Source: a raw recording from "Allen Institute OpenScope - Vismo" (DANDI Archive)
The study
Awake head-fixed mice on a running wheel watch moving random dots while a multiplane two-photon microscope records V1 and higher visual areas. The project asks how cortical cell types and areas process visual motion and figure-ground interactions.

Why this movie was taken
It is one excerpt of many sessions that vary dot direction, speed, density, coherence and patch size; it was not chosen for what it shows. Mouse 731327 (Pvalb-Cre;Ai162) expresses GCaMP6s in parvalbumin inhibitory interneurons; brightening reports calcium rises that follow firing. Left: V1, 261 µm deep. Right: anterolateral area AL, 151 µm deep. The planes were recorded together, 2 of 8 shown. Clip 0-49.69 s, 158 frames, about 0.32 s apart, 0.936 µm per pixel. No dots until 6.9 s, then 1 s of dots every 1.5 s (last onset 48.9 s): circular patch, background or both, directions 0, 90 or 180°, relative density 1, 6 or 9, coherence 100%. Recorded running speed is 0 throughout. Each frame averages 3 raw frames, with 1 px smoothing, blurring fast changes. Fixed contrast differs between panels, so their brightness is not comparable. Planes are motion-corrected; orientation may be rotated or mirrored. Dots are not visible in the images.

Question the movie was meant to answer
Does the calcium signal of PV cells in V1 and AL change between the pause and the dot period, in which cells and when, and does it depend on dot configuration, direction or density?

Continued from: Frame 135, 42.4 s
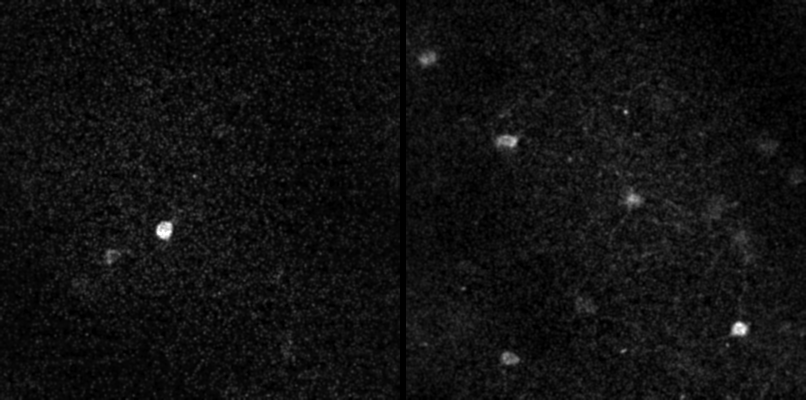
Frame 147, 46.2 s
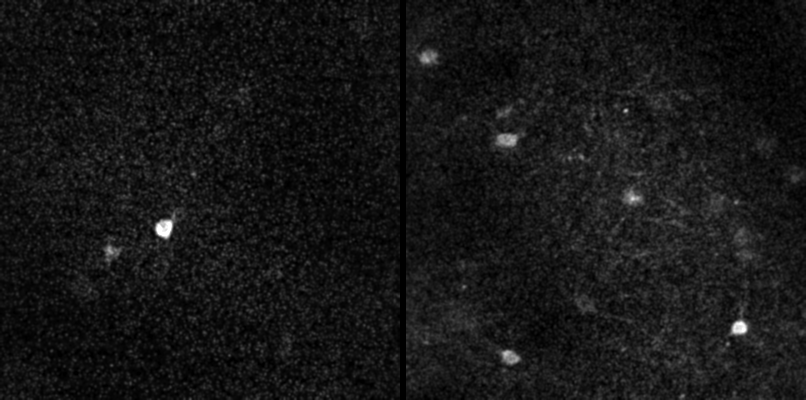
PV neurons in both areas brighten together during the twenty-sixth dots (44.4-45.4 s), making this one of the better candidates for shared excitation. In AL, the lower-right neuron is at its dimmest at 44.3-44.6 s, with a darker centre, strengthens by 44.9 s, and at 45.6 s is about half brighter, with several dendrites standing out. The faint soma beside the oval cell more than doubles, and the central one rises more weakly. In V1, the bright neuron dips at 44.6 s and regains about a quarter by 45.3 s. Calcium from a burst of firing, driven by pyramidal cells in each area, would fit. The twenty-fifth dots (42.9-43.9 s, sparse) produced no such rise, so the response is not reliable, and spontaneous network activity is also possible.

The V1 neuron brightens again at 46.2 s, as the twenty-seventh dots begin (45.9 s), but both areas shift sideways by over 1 µm in that step. The lower-right neuron's lateral dendrite fades while its soma stays bright, the lower-left soma brightens abruptly, and the soma below centre returns with a long process, so refocusing contributes. A field-wide glow also starts, so AL's clearer fine processes need not reflect calcium alone.

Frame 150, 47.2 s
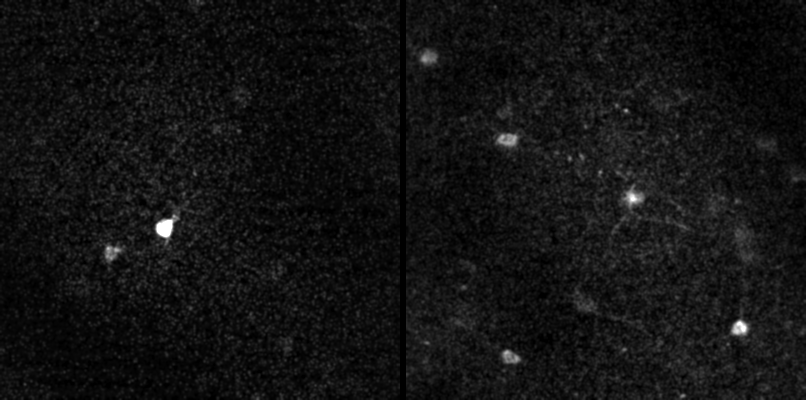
The bright V1 PV neuron shows its strongest calcium signal yet across the twenty-seventh dots (45.9-46.9 s, patch on dense background). Its soma, still patchy at 46.2 s, fills by 46.8 s and remains full at 47.2 s, after offset, while short processes stand out on opposite sides. The faint neighbour brightens in step, by more than a third from 46.2 to 47.2 s, and gains a patchy rim. A rise shared by the pair suits dot-driven input from common local pyramidal cells, adding to residual calcium and outlasting the dots because GCaMP6s decays slowly. Shared spontaneous input remains possible, and saturation hides the bright cell's peak. The field-wide glow that accompanies dense backgrounds is strong here but far too small to fill the soma.

In AL, the central neuron's soma brightens by about half between 46.5 and 47.2 s, with a descending process and curved lateral dendrites becoming visible, consistent with calcium spread through its arbor. Yet the lower-right soma does not rise and becomes patchier by 47.2 s, and the upper oval and lower-left cells regain rims, the latter dimming. Excitation in AL is therefore selective, and axial movement again contributes.

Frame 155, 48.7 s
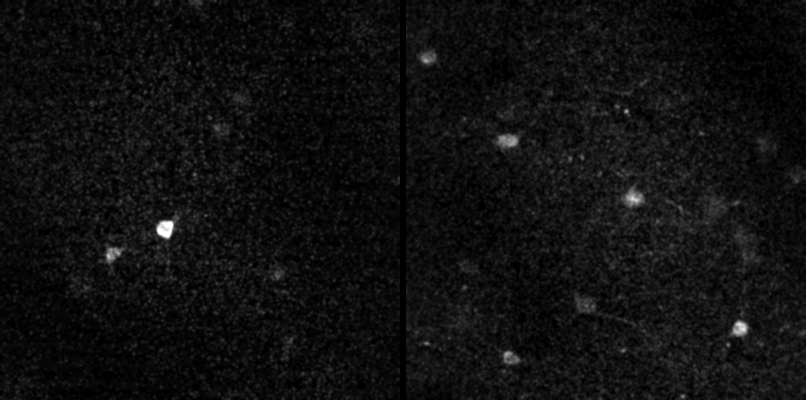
The bright V1 PV neuron holds its calcium near the peak until the twenty-eighth dots (47.4-48.4 s) are almost over, and then begins to lose it. Its signal changes by only a few per cent through 48.1 s, when interior patches return, and is about a tenth lower with a plain darker centre by 48.7 s, while the short processes on either side weaken. Firing sustained by these dots could have held the level up, or a strong earlier burst could be decaying slowly behind display saturation; no new rise shows that this presentation excited the cell. The neighbour stays about as bright, and two faint somata farther away become clearer by 48.4-48.7 s, so a focal shift may contribute.

In AL, the lower-right neuron dims by about a fifth, and the central and uppermost cells also weaken, so there is no shared excitation despite the dense background. The central neuron's descending process fades, is visible again at 48.4 s and is lost by 48.7 s, while its soma becomes broader. The upper oval cell brightens briefly at 48.1 s region and then loses its rim, and the soma below centre sharpens. Falling firing would explain the dimming somata, and axial movement the altered outlines.

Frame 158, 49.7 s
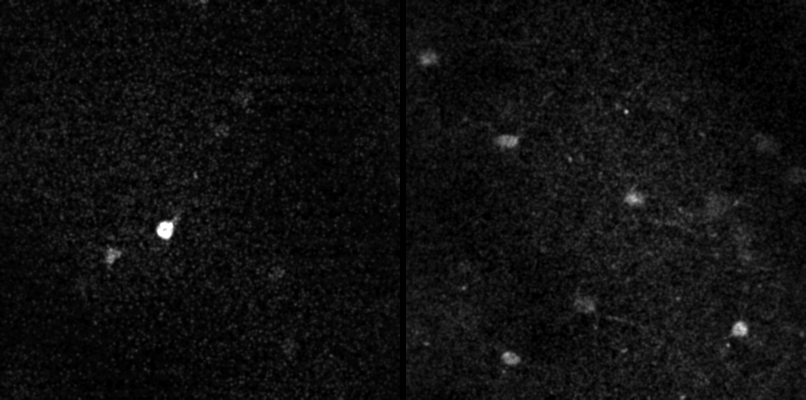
The bright V1 PV neuron stops dimming as the twenty-ninth dots begin (48.9 s, a dense patch without background), with at most a small calcium rise by 49.7 s. A short process becomes clearer. Dot-driven firing could do this, but so could spontaneous firing or a focal shift, and the neighbour fades by about a quarter rather than joining in. In AL, the lower-right, upper oval, central and uppermost neurons all dim, while the lower-left one becomes a fuller oval, so no excitation appears before the clip ends mid-presentation.

Across the clip, no PV soma responds to every dot period. Averaged over the 28 complete presentations, the bright V1 neuron rises by about 5% in the dot window, and in 18 of them individually, which suggests weak and variable drive on top of larger, slow transients. AL's meshwork of fine processes rises by about 6% on average after allowing for the even, field-wide glow, whereas the bright AL somata tested show no reliable average rise. The glow follows dense backgrounds and is nearly absent with patches alone; it switches within about a frame even in dim tissue, so it is probably largely screen light. Direction and density effects on firing remain unresolved.

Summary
PV interneurons pool excitation from many nearby pyramidal cells and, in general, return fast inhibition that sets network gain and timing. Here their GCaMP6s signal reports firing slowly, so responses to dots 1.5 s apart can overlap.

Before the dots (0-6.9 s) the signals already varied, including a shared AL rise near 3.5 s. During the first two presentations, PV neurons in both areas brightened together: by 8.5-9.3 s the bright V1 neuron and the lower-right, oval, central and uppermost AL neurons were roughly 55-70% above their pre-dot means. The bright V1 neuron then stayed elevated and went through larger transients from 19 s on, peaking near 19.9, 22.2, 25.3, 30.1, 32.9, 35.4, 42 and 46.8 s. Its fainter neighbour joined some of these (30.1, 32.9, 46.8 s) and not others (19.9, 35.4 s).

In AL, shared rises recurred around 9, 26 and, more weakly, 38.9 and 45.6 s, while other presentations excited one cell or none. AL dendrites were exchanged within fractions of a second (14.2, 42.4 s), which calcium cannot do. Both areas also slid sideways together by up to about 3 µm, so axial brain movement probably altered signals too; in other work, axial shifts of several micrometres occur in awake mice and change the brightness of small structures [PMC7318612].

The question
The movie answers in part. Averaged over 28 complete presentations, the bright V1 neuron rises by about 5% (standard error about 2.5%), in 18 of 28 trials. AL's meshwork of fine processes rises by about 6%, more reliably. The lower-right, oval and central AL somata show no reliable average response, although they rise with some presentations (second, 9 s; thirteenth, 26 s).

Configuration matters for the diffuse signal. A faint glow across both fields accompanies backgrounds of density 6 or 9, is small at density 1, and is absent in the four patch-only trials. It is nearly even, reaches cell-poor tissue and switches within about a frame, so it is probably largely stimulus light reaching the detector, not PV calcium. Allowing for it, AL's fine processes rise with backgrounds of every density, including the sparsest (about 9%), but not with patches alone; that part is the best evidence here for dot-driven PV calcium. For single cells, dependence is unresolved: the V1 neuron averages higher when the background moves at 180° (six trials) than at 0° (six trials), but the trials differ in density and patch, and saturation and movement limit the test.

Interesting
1. The bright V1 neuron roughly doubles its mean signal, from before the dots to after 19 s, although running stays at zero. Arousal, facilitation by repeated dots or focal drift could explain this. I am moderately sure of the transients and unsure of the cause. Pupil and face recordings, plus long dot-free periods, would test it.

2. Four AL cells (lower-right, oval, uppermost and a faint one beside the oval) fluctuate together, before the dots as well as during them, while the central and lower-left cells mostly follow other courses. Shared input or electrical coupling could do this, but so could a common axial shift; sideways shifts explain little of it. In other work, nearby V1 PV cells are broadly tuned yet often respond differently [PMC7618320]. Confidence is moderate for the grouping and low for its cause. Focus-corrected correlations across many pairs would test it.

3. AL dendrites sometimes brighten with their soma, as in the lower-right neuron at 45.6 s, and sometimes fade while it stays bright, as by 46.2 s, when both areas had just shifted. Branch-specific calcium is possible, but movement is likelier. Fast volumetric imaging with a calcium-independent red marker would separate them.

